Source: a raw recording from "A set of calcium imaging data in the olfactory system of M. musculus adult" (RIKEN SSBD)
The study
In vivo two-photon GCaMP imaging in the adult mouse olfactory system, from sensory neurons to mitral/tufted cells, comparing activity during nasal airflow (natural breathing, artificial sniffing or continuous flow) and during odors at several dilutions.

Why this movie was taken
It is one trial of a series on mechanosensory (airflow) responses, filming olfactory sensory neuron cell bodies in the olfactory epithelium of a living mouse. GCaMP (variant not recorded) is brighter when calcium rises. Artificial sniffing, about one cycle per 0.6 s, is inferred; so are the site and an odor of unknown identity (folder name 'OE_odor'). No stimulus trace exists; odor onset is estimated at about 49 s. Both panels show the same 509 x 24 µm strip, 0.66 µm per pixel. Top: fluorescence in gray, lightly smoothed. Bottom: dF/F against the mean of 42-47 s, blurred by 3 µm: black no change, red +18%, yellow +48%, white +90% or more, blue -15%, cyan -30%. There are 282 frames, 0.106 s apart, each the mean of 3 scans, covering 30.0 to 59.8 s of a 60 s recording. Motion and bleaching are not corrected; airflow may move the tissue.

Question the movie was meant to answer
Does calcium in these cell bodies change during artificial sniffing or around the presumed odor time, and if so, in which cells and when?

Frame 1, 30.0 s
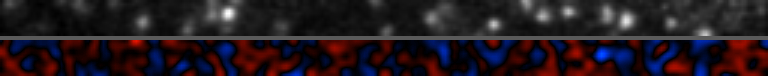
The olfactory sensory neurons filmed here are bipolar cells. Each sends a dendrite to the mucus, where its cilia carry usually a single type of odorant receptor, and an axon to the olfactory bulb. In other work, a bound receptor acts through Golf and adenylyl cyclase III to raise cAMP, which opens CNG channels. The calcium that enters, amplified by a chloride current and by spiking that opens voltage-gated channels, reaches the soma, where GCaMP reports it. Some of these neurons also respond to airflow pressure through the same cascade, so each artificial sniff could drive them before any odor arrives. The trial asks which cells follow the sniffs and which respond to odor.

At 30 s, about 19 s before the presumed odor, the neurons appear to be near rest. Around a dozen somata stand out as compact spots among dimmer neighbors, which could reflect higher resting calcium, more GCaMP or better focus; brightness alone does not mean activity. Relative to the later 42-47 s baseline, small rises and dips are scattered across the strip, and most do not outline a soma. The exception is the deepest dip, about 17%, which sits on the dimmer soma of a close bright pair: its calcium may be lower than at baseline, or the cell may be slightly displaced. The strongest rise, at the strip's edge, is only modest and probably noise or slight tissue movement. One frame cannot show sniff-locking.

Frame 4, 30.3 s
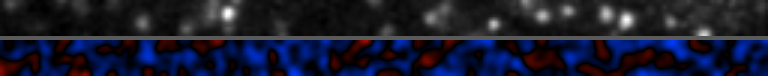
No olfactory sensory neuron rises clearly above baseline in these 0.3 s, about half an artificial sniff. Most bright somata keep nearly the same brightness and position. The strip as a whole dims by about 3%, with scattered rises and dips giving way to mostly shallow dips by 30.3 s, in the dim spaces between somata as much as in the cells. The dimmer soma of the close bright pair does the opposite, climbing from about 13% below baseline to about 4% above it.

The shared dimming argues against many neurons lowering their calcium together. Neighboring neurons usually express different receptors and should differ in airflow sensitivity, and soma calcium and GCaMP usually take several tenths of a second or longer to decay, so a real fall should be patchy and soma-shaped. A small shift in focus as airflow or breathing moves the epithelium, or a fluctuation in laser or detector signal, is more likely. Of these, only movement could brighten one cell while its surroundings dim, although a small calcium rise in that soma is also possible. If both changes recur every 0.6 s, they are tied to the sniff, but the paired cell would still have to keep calcium-like kinetics to count as mechanosensory.

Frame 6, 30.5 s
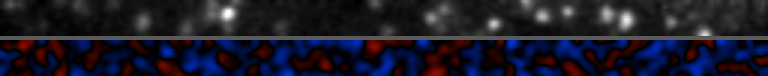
The olfactory sensory neurons still show no calcium event that stands out from the flicker. The bright somata hold their brightness and position, and no rise or dip stays on one soma through the 0.2 s.

The small changes reshuffle with almost every 0.1 s frame, in the dim tissue between somata as well as in the cells. Calcium bound to GCaMP in a soma usually clears over several tenths of a second, so a real response should persist on the same cell for several frames. Patches this brief are most likely detection noise, which looms large in dF/F where resting fluorescence is low.

The strip-wide dimming has partly lifted by 30.5 s, with rises and dips now more evenly mixed. A recovery this quick and this widespread fits a passing shift in focus or signal level better than many neurons changing calcium together. One dip and recovery within a single 0.6 s cycle cannot tie it to the sniff.

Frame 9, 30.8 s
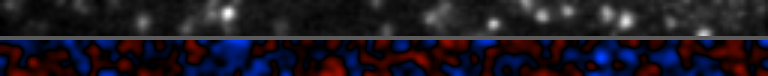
Still no olfactory sensory neuron shows a calcium rise, but a few bright somata now carry dips that outlast the flicker. In two neighboring bright cells, a shallow dip appears by 30.6 s and stays through 30.8 s. In one of them it sits on the cell's flank rather than its center. The brightest soma and the tissue around it also stay below baseline, while the dim tissue elsewhere shows many small rises, especially at 30.6 and 30.7 s.

Opposite changes in somata and surroundings argue against laser or detector drift, which would move everything the same way. The off-center dip suggests the epithelium has moved slightly from its baseline position, perhaps with airflow, and a close pair of somata also looks less distinct at 30.8 s. A real calcium fall, or higher calcium in these cells at 42-47 s, remains possible, but should be centered on the soma. Nothing here can yet be tied to the sniff.

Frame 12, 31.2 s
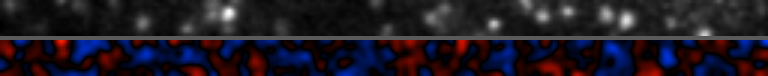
The olfactory sensory neurons still give no calcium response that stays on one soma. In the two neighboring bright cells, the dips give way to weak, partial rises at 31.0 and 31.1 s, then a dip returns beside and between them at 31.2 s. Calcium could rise that fast, but soma calcium and GCaMP usually fall too slowly for such a rise to disappear in 0.1 s. Slight movement plus noise fits better, so the earlier dips probably do not mark a sustained drop in calcium.

Across the strip, shallow dips dominate again at 31.0 and 31.1 s, in dim tissue as well as around somata, and give way to a mixed pattern by 31.2 s. This comes about 0.7 s after the dimming near 30.3 s, close to one artificial sniff. Airflow may be moving the epithelium through focus each cycle, but two occurrences cannot rule out a chance signal fluctuation, and the dimming is not cell-specific enough to suggest mechanosensory activity.

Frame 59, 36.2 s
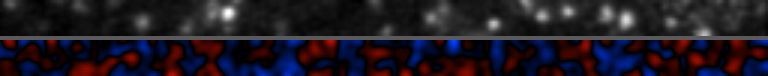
The olfactory sensory neurons remain near rest through about eight more artificial sniffs, but the epithelium now clearly follows the sniff. Somata and dim tissue over most of the strip brighten and dim together by about 3%, with dips recurring roughly every 0.6 s from 31.6 to 35.8 s. Single cycles vary, as in the short gap between the dips at 35.3 and 35.7-35.8 s, but the rhythm holds. Reversals within 0.1-0.2 s across so many cells are too quick and too uniform for calcium handling in separate neurons, so airflow probably shifts the tissue slightly through focus each cycle.

The close bright pair keeps running opposite to the strip. The dimmer soma reaches about 18% above baseline at 32.2 s, as the strip dims, and is about 11% below it 0.2 s later. A swing that large is soma-shaped, as a mechanosensory response would be, but it falls faster than soma calcium and GCaMP usually clear, so movement explains it better.

No soma holds a rise. If repeated airflow were newly recruiting a cell, calcium should build up in that soma from cycle to cycle, and none does. A neuron already held at a steady, sniff-driven plateau would be missed, because the 42-47 s baseline would probably include the same drive.

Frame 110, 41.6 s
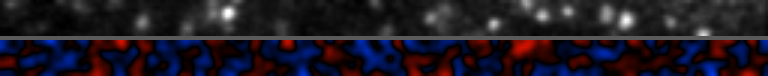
The olfactory sensory neurons remain in the same steady state after about nine more artificial sniffs. The same somata are bright, in the same places, and none holds a calcium rise. Their mean brightness is within a few percent of the 42-47 s baseline, so that window should be a fair reference for the presumed odor.

The tissue keeps moving with the sniff: dips are widespread at 40.5 s and again at 41.1-41.2 s, with more rises at 40.8 and 41.5 s, one step of the same 0.6 s rhythm. Individual somata take part by different amounts and in different directions. A soma cut off by the strip's edge brightens with the strip, so its rise at 41.5-41.6 s and its dip at 41.2 s are probably edge movement. The dimmer soma of the bright pair still runs opposite. Its largest rise, about 19% at 37.6 s, coincides with a strip-wide dip, appears within 0.1 s, and is almost gone 0.1 s later. In a single glance this could pass for a calcium event, but soma calcium should outlast one frame. Such a mixture of signs fits somata lying at different depths or edges of the focal plane better than selective mechanosensory firing.

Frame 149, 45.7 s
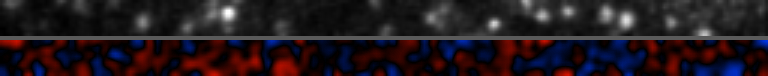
The olfactory sensory neurons show no change in resting state after about seven more artificial sniffs, and the tissue goes on following the sniff. Dips dominate the strip at 44.7-44.8 s and again at 45.4-45.5 s, while rises dominate at 45.0-45.1 s and 45.6-45.7 s, continuing the 0.6 s rhythm that points to sniff-linked movement of the epithelium.

The close bright pair continues to run opposite. The dimmer soma is up by about 10-13% at 44.7-44.8 s and 45.4-45.5 s, when its surroundings dip, and down at 45.0-45.1 s and 45.6 s; its brighter partner does the same more weakly. A mechanosensory calcium response could repeat with each sniff, but soma calcium and GCaMP usually clear too slowly for a cell to fall from well above to below baseline within 0.1-0.2 s. Airflow probably carries these cells into focus as it carries much of the rest of the strip out. The behavior has lasted for dozens of sniffs without building up, which also suits movement. These frames lie inside the baseline window, so any steady sniff-driven calcium would be cancelled out.

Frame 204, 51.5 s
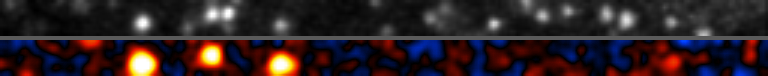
Three olfactory sensory neurons respond strongly, the first clear calcium event of the trial. After a slight early climb in the third cell, calcium rises abruptly in the outer two at 48.6 s and more gradually in the middle cell over the next 0.1 s, close to the presumed odor time. All three then keep climbing over about five sniffs. The third cell rises fastest, the first passes 90% above baseline by about 50.4 s, and the middle one is still climbing until about 51.5 s. The odor probably binds receptors these cells express, opening CNG channels through cAMP and driving firing that loads the soma with calcium faster than it clears.

The rises fill whole somata and persist, unlike the sniff-timed movement. The bright neighbor almost touching the middle cell stays within a few percent of baseline, so focus or signal drift cannot explain the pattern; different receptors can. A soma cut off by the strip's edge also rises weakly, by 10-15%, from about 49 s.

A fourth whole soma, farther along, stays flat until 50.3 s and then jumps to about 25% above baseline, roughly three sniffs after the others. Low affinity could delay a response, but this cell stays flat in three other trials of the same field in which the main three respond, so a spontaneous event is as likely.

Small dips in the active cells near 50.8 and 51.4 s coincide with dips across the strip, suggesting tissue movement on a calcium plateau. A pressure change at odor delivery remains possible, because no odor-free control excludes it.

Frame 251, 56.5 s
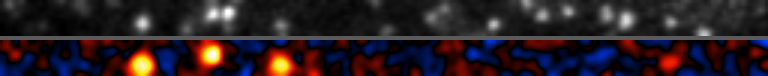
The same three olfactory sensory neurons still hold raised calcium about 7 s after the presumed odor onset, but the response is now waning. The two outer cells have dropped from about 90% or more above baseline to roughly 50-80%, while the middle cell has lost little and its touching neighbor stays near baseline. The late, weaker fourth neuron fell to about 10% above baseline from 53 s, close to the flicker, and then rose again to about 20% at 56.2-56.5 s. This second, separate rise is not shared by the main three, so that cell is probably not simply following the same odor drive.

The slow, partial decline of the main three suggests that drive is weakening rather than ending abruptly. Adaptation is one candidate: in other work, calcium-calmodulin lowers the CNG channels' sensitivity to cAMP. Odor washing out would look similar, and no stimulus trace can separate them. Bleaching alone would also dim the inactive somata, which hold steady.

The third cell brightens at 55.8 and 56.4 s and dims between, along with the strip. Its swing is about the same fraction of its light as before the response, so sniff-linked movement of a brighter cell explains it without odor pulses at each sniff.

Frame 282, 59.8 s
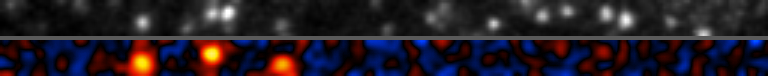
The same three olfactory sensory neurons still hold calcium well above baseline about 11 s after the presumed odor onset, though the response keeps waning. Over the last second the outer two average about 50% above baseline and the middle cell, which has declined least, about 65%; its touching neighbor stays within a few percent of baseline. The weaker fourth neuron is back near the flicker, at under 10%. Continuing but weakening drive probably sustains the calcium; slow clearance could contribute, and the movie ends before recovery.

The outer two cells brighten with the strip at 58.7 and 59.4-59.5 s and dim with it at 59.3 and 59.7 s, while the middle one follows the sniff only weakly. The outer cells swing by about the same fraction of their own light as they did before the odor, which is what movement predicts for cells that have simply become brighter. Sniff-timed calcium pulses are not needed.

The dimmer soma of the bright pair still runs opposite, up at 58.6, 59.3 and 59.7 s and down at 58.7 and 59.4 s. Its unchanged size and abrupt reversals favor sniff-linked movement, but a mechanosensory response cannot be excluded. The trial therefore supports a selective, probably odor-evoked response, without clear sniff-locked calcium.

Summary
Olfactory sensory neurons turn receptor binding into current through cAMP and CNG channels; calcium entry, including that brought by spiking, reaches the soma, where GCaMP reports it. From 30 to 48 s no soma held a rise. Most of the strip instead brightened and dimmed together by about 3% every 0.6 s, matching the inferred artificial sniff, while a few somata ran opposite. Reversals within 0.1-0.2 s and mixed signs fit tissue moving slightly with airflow.

Calcium rose in three somata from about 48.6 s and climbed over several sniffs, with the highest values at about 50.5-53 s. The bright cell touching the middle responder stayed near baseline. Such selectivity fits an odor binding receptors that only some cells express. A soma at the strip's edge rose weakly from about 49 s. A fourth whole soma jumped by about 25% only at 50.3-50.6 s, faded, and rose again near 56 s. The main response then waned, perhaps through adaptation or odor loss, leaving the three roughly 50-65% above baseline in the last second.

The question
The movie answers partly. Calcium clearly changes around the presumed odor time: three somata rise together from about 48.6 s and are still raised at 59.8 s. The same three rise in three other trials of this field, starting between about 48.3 and 48.9 s, so the response is tied to a repeated stimulus. The late fourth neuron responds only in this trial and may be spontaneous. The odor itself is inferred; a pressure change at delivery remains possible.

Before that, no soma shows a calcium-like response to sniffing. Sniff-timed signals are present throughout, but they look like movement. In other work, OSN somata in awake mice can follow single respiration cycles [PMC9354957], so small sniff-locked calcium signals could be hidden beneath the movement, and steady sniff-driven calcium would be cancelled by the 42-47 s baseline. Without a period of no airflow, absence of mechanosensory activity cannot be concluded.

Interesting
1. The responders differ in time course. The third cell rises fastest and peaks near 51 s, the first near 51.5 s, and the middle one near 52.3 s, and the middle cell declines least. The peak order is the same in the three other trials, so it is probably a property of the cells, such as receptor affinity, odor access or indicator level. Test: several dilutions, then receptor identification in the same cells.

2. The first neuron's calcium seems to climb in sniff-spaced steps, but this cell also brightens with every sniff before the odor. The middle cell, which hardly follows the sniff, climbs smoothly. Movement therefore probably makes much of the stepping, although odor arriving in pulses is not excluded. Test: record airflow and compare with continuous flow.

3. The dimmer soma of a bright pair swings about 10% either way, opposite to the strip, in all four trials and with the same size before and during the odor. Movement is likelier than mechanosensory calcium, since it falls within 0.1-0.2 s. Test: image a calcium-insensitive marker alongside GCaMP, and block adenylyl cyclase or CNG channels during odor-free sniffing.

